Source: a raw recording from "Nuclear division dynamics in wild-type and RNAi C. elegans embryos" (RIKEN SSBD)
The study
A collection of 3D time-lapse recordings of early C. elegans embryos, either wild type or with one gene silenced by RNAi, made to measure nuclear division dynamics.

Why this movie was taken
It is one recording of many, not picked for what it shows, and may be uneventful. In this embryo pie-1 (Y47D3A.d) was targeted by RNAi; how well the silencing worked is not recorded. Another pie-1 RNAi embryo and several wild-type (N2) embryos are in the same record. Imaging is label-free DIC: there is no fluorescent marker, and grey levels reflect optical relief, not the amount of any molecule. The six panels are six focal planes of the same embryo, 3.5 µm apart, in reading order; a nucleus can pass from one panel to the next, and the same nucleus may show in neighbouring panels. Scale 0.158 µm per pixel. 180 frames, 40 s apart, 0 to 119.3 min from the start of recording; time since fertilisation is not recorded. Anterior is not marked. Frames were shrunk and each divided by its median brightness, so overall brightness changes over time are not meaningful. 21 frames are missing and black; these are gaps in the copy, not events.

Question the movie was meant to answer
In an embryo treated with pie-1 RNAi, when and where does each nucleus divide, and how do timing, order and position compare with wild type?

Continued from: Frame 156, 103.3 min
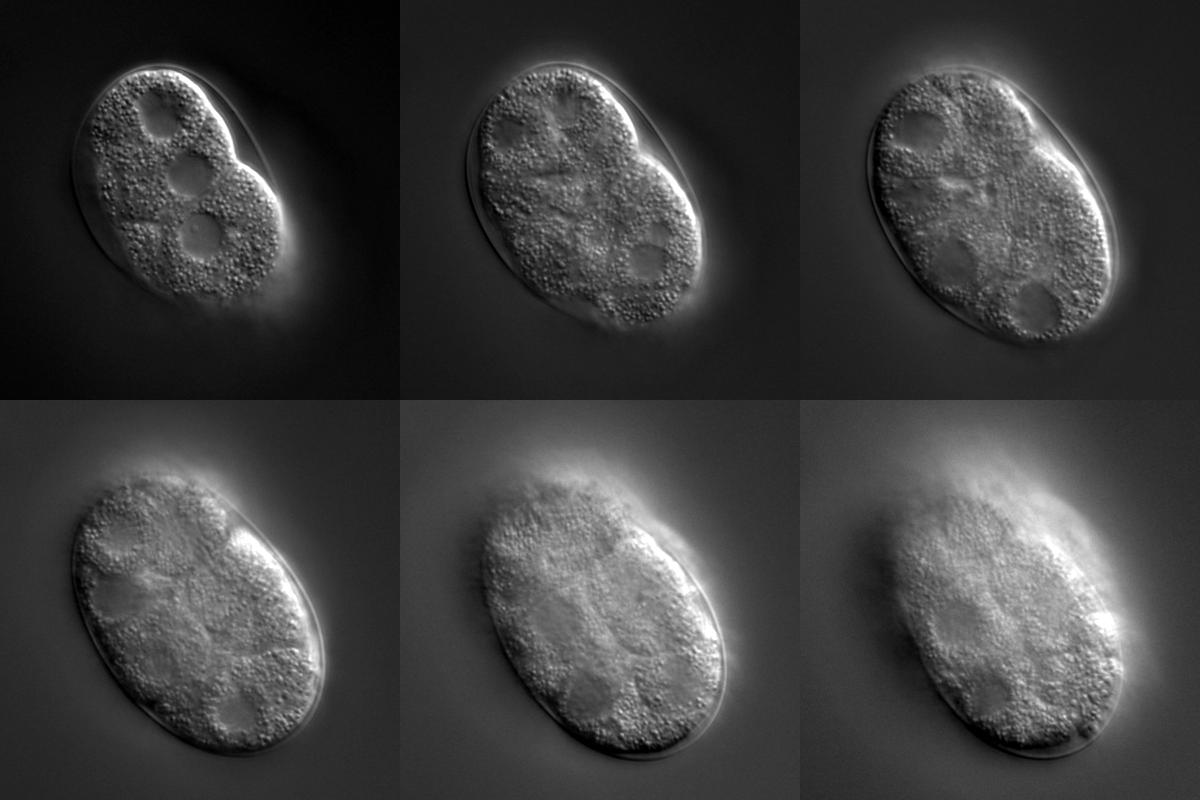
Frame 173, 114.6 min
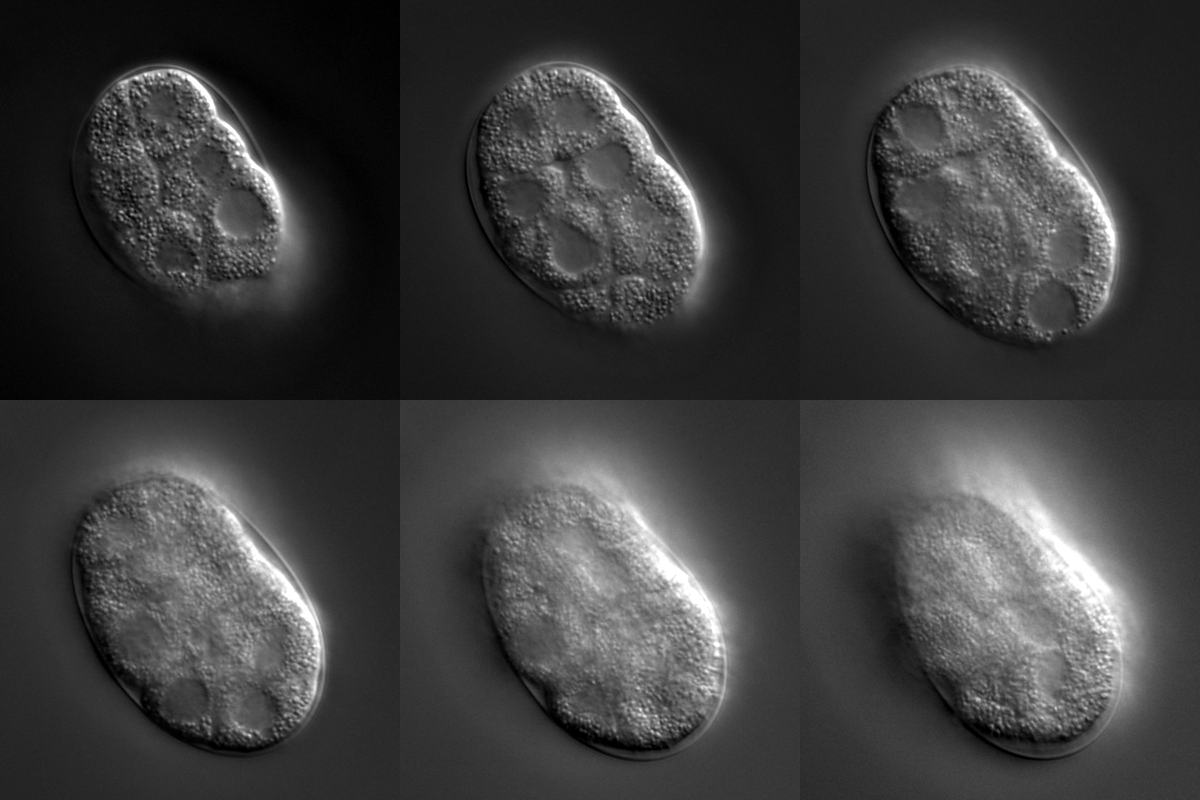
Most of the embryo remains in interphase, with cells enlarging their nuclei while the whole mass rolls again about its long axis. Round, smooth nuclei on one flank have come shallower and those on the other have sunk, all in the same direction. The clearer boundaries in the shallow planes are thus probably existing partitions turned into view, since I see no new furrow there.

The clefts left by MS and E smoothed out by about 107–110 min, as expected if cytokinesis ended or rounded neighbours re-adhered. Their daughter nuclei are still unresolved; vague deep clear zones could be them, but the roll may have carried them below the imaged depth.

A large, deep nucleus on the rising flank fades in the deepest plane over 112–115 min but sharpens in the plane above, so it is rising rather than entering mitosis.

The eight AB cells have been in interphase since about 85 min, and P2's daughters have kept their nuclei for over 40 min since P2's mitosis. In an N2 embryo the first of P2's daughters entered mitosis about 19 min after P2 and ahead of the AB cells. The delay in P2's descendants thus looks longer than that in the rest of this slow embryo.

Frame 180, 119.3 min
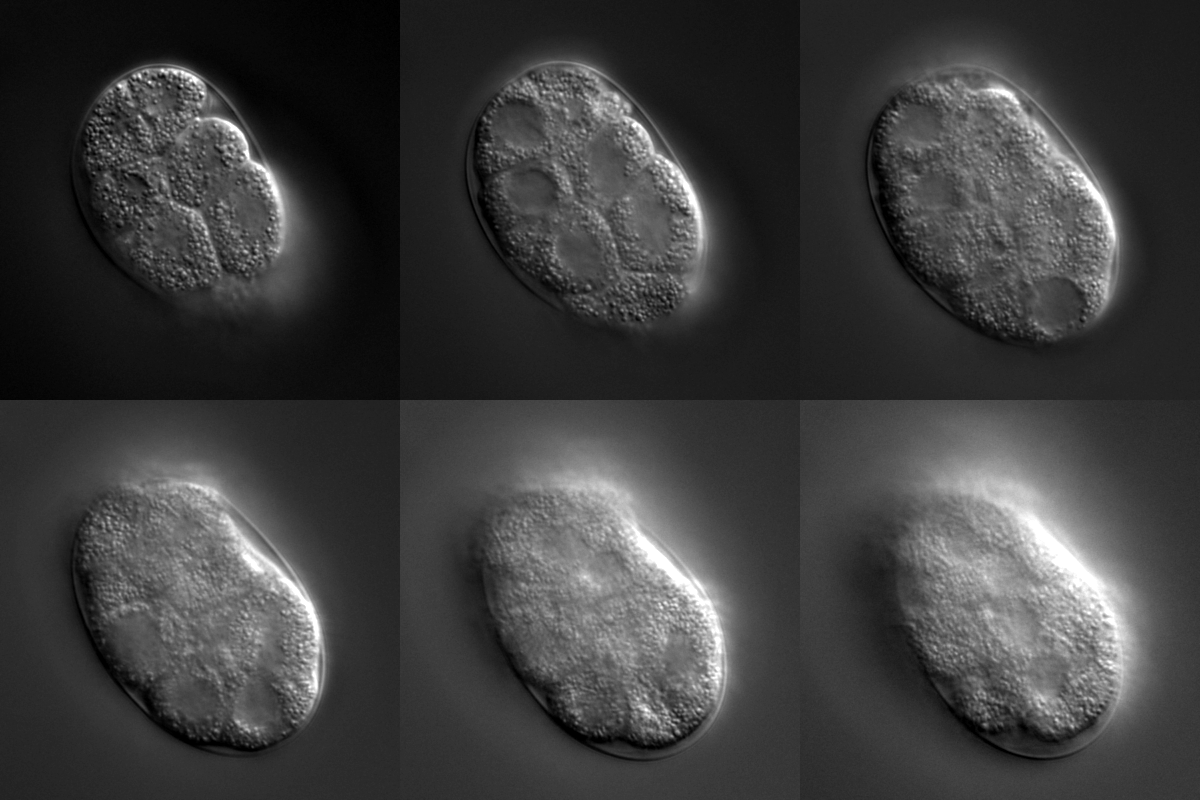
Two of the eight AB cells are probably beginning their next mitosis as the recording ends. These neighbours on one flank came from the shallow ABp daughter that cleaved near 83 min. Their large nuclei were sharply outlined at 114.6 min, softened from about 117 min, and by 119.3 min have blurred edges, consistent with early envelope breakdown. At the same time these cells bulge and a cleft deepens between them and the posterior cell, as expected if their cortices stiffen and round. No cleavage is resolved.

The posterior cell across that cleft, one of P2's daughters, also loses its clear nucleus at about 116–117 min, so it may be entering mitosis too; its sister keeps a smooth nucleus.

The roll explains part of this: opposite-flank nuclei come shallower while these sink by about one plane. Yet the fading nuclei do not reappear sharply below.

The AB cells' cycle, from one loss of nucleus to the next, has lasted about 38 min, against about 18 min in an N2 embryo. P2's daughter took about 47 min, against 19 min, and has lost its usual lead over the AB cells. Only one N2 embryo was timed this late, and silencing is unverified.

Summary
Maternal products drive this embryo's first divisions, with PAR polarity setting daughter size and cycle timing. The pronuclei met by about 2.7 min, and the zygote cleaved from about 11 min into a larger AB and smaller P1. AB entered mitosis near 26.7 min and P1 near 34–35 min, giving four cells by 37–39 min. ABa and ABp followed at 49–51 min, EMS at 60–62 min and P2 at about 69–70 min, with P2's cleft deep by 71 min. The four AB granddaughters entered mitosis at about 76–80 min and cleaved around 81–83 min. MS and E lost their nuclei at 94–98 min. At the end, two of the eight AB cells and probably one of P2's daughters were entering mitosis.

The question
The order of division is that of wild type: AB, P1, ABa and ABp together, EMS, P2, the AB granddaughters together, then MS and E. Daughter sizes and positions also look normal. The timing does not. From one loss of a clear nucleus to the next, AB to ABa took 24 min here, 13 min in two N2 embryos and about 15 in the other *pie-1* RNAi embryo; P1 to EMS took about 26, 15–16 and 17 min; P1 to P2 about 33, 19 and 22 min. Because the sibling with the same treatment runs close to N2, the slowing belongs to this embryo and cannot be assigned to *pie-1*. P2 divides about 7 min after EMS, with no EMS-like speed, but division timing does not report fate, and silencing is unverified. After about 93 min crowding and rolling make furrows hard to place.

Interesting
1. The slowing is uneven. Most cycles from AB onward are stretched 1.6–2 fold, but P1 trails AB by 7–9 min, against 1–2 min in N2, and EMS trails ABa by about 11 min, against 3–5. Cooling alone should stretch these roughly equally. After UV-C damage, ABa and ABp are delayed more than AB, and P2 more than P1 [PMC5058509], so replication stress, perhaps from illumination, is a candidate. Confidence: high for the slowing, low for the cause. Test at controlled temperature and light dose, with and without *atl-1* or *chk-1* RNAi.

2. P2's daughters are the latest of all. In an N2 embryo the first entered mitosis about 19 min after P2 and before the eight AB cells; here neither did for about 46 min. This is the opposite of a hurried, EMS-like lineage. Confidence: moderate for the delay, low for any link to *pie-1*. Lineage-trace with a histone marker and an *end-1* reporter in several *pie-1* RNAi embryos, to relate cycle length to fate.

3. The whole embryo rocks about its long axis: one flank rises over about 66–80 min, sinks again over 83–100 min, and rises once more after 108 min. Chiral cortical flow or the pressure of rounding mitotic cells could drive it. Confidence: moderate for the movement, low for cause. Compare uncompressed embryos, and image myosin while reducing contractility with a temperature-sensitive *nmy-2* allele.

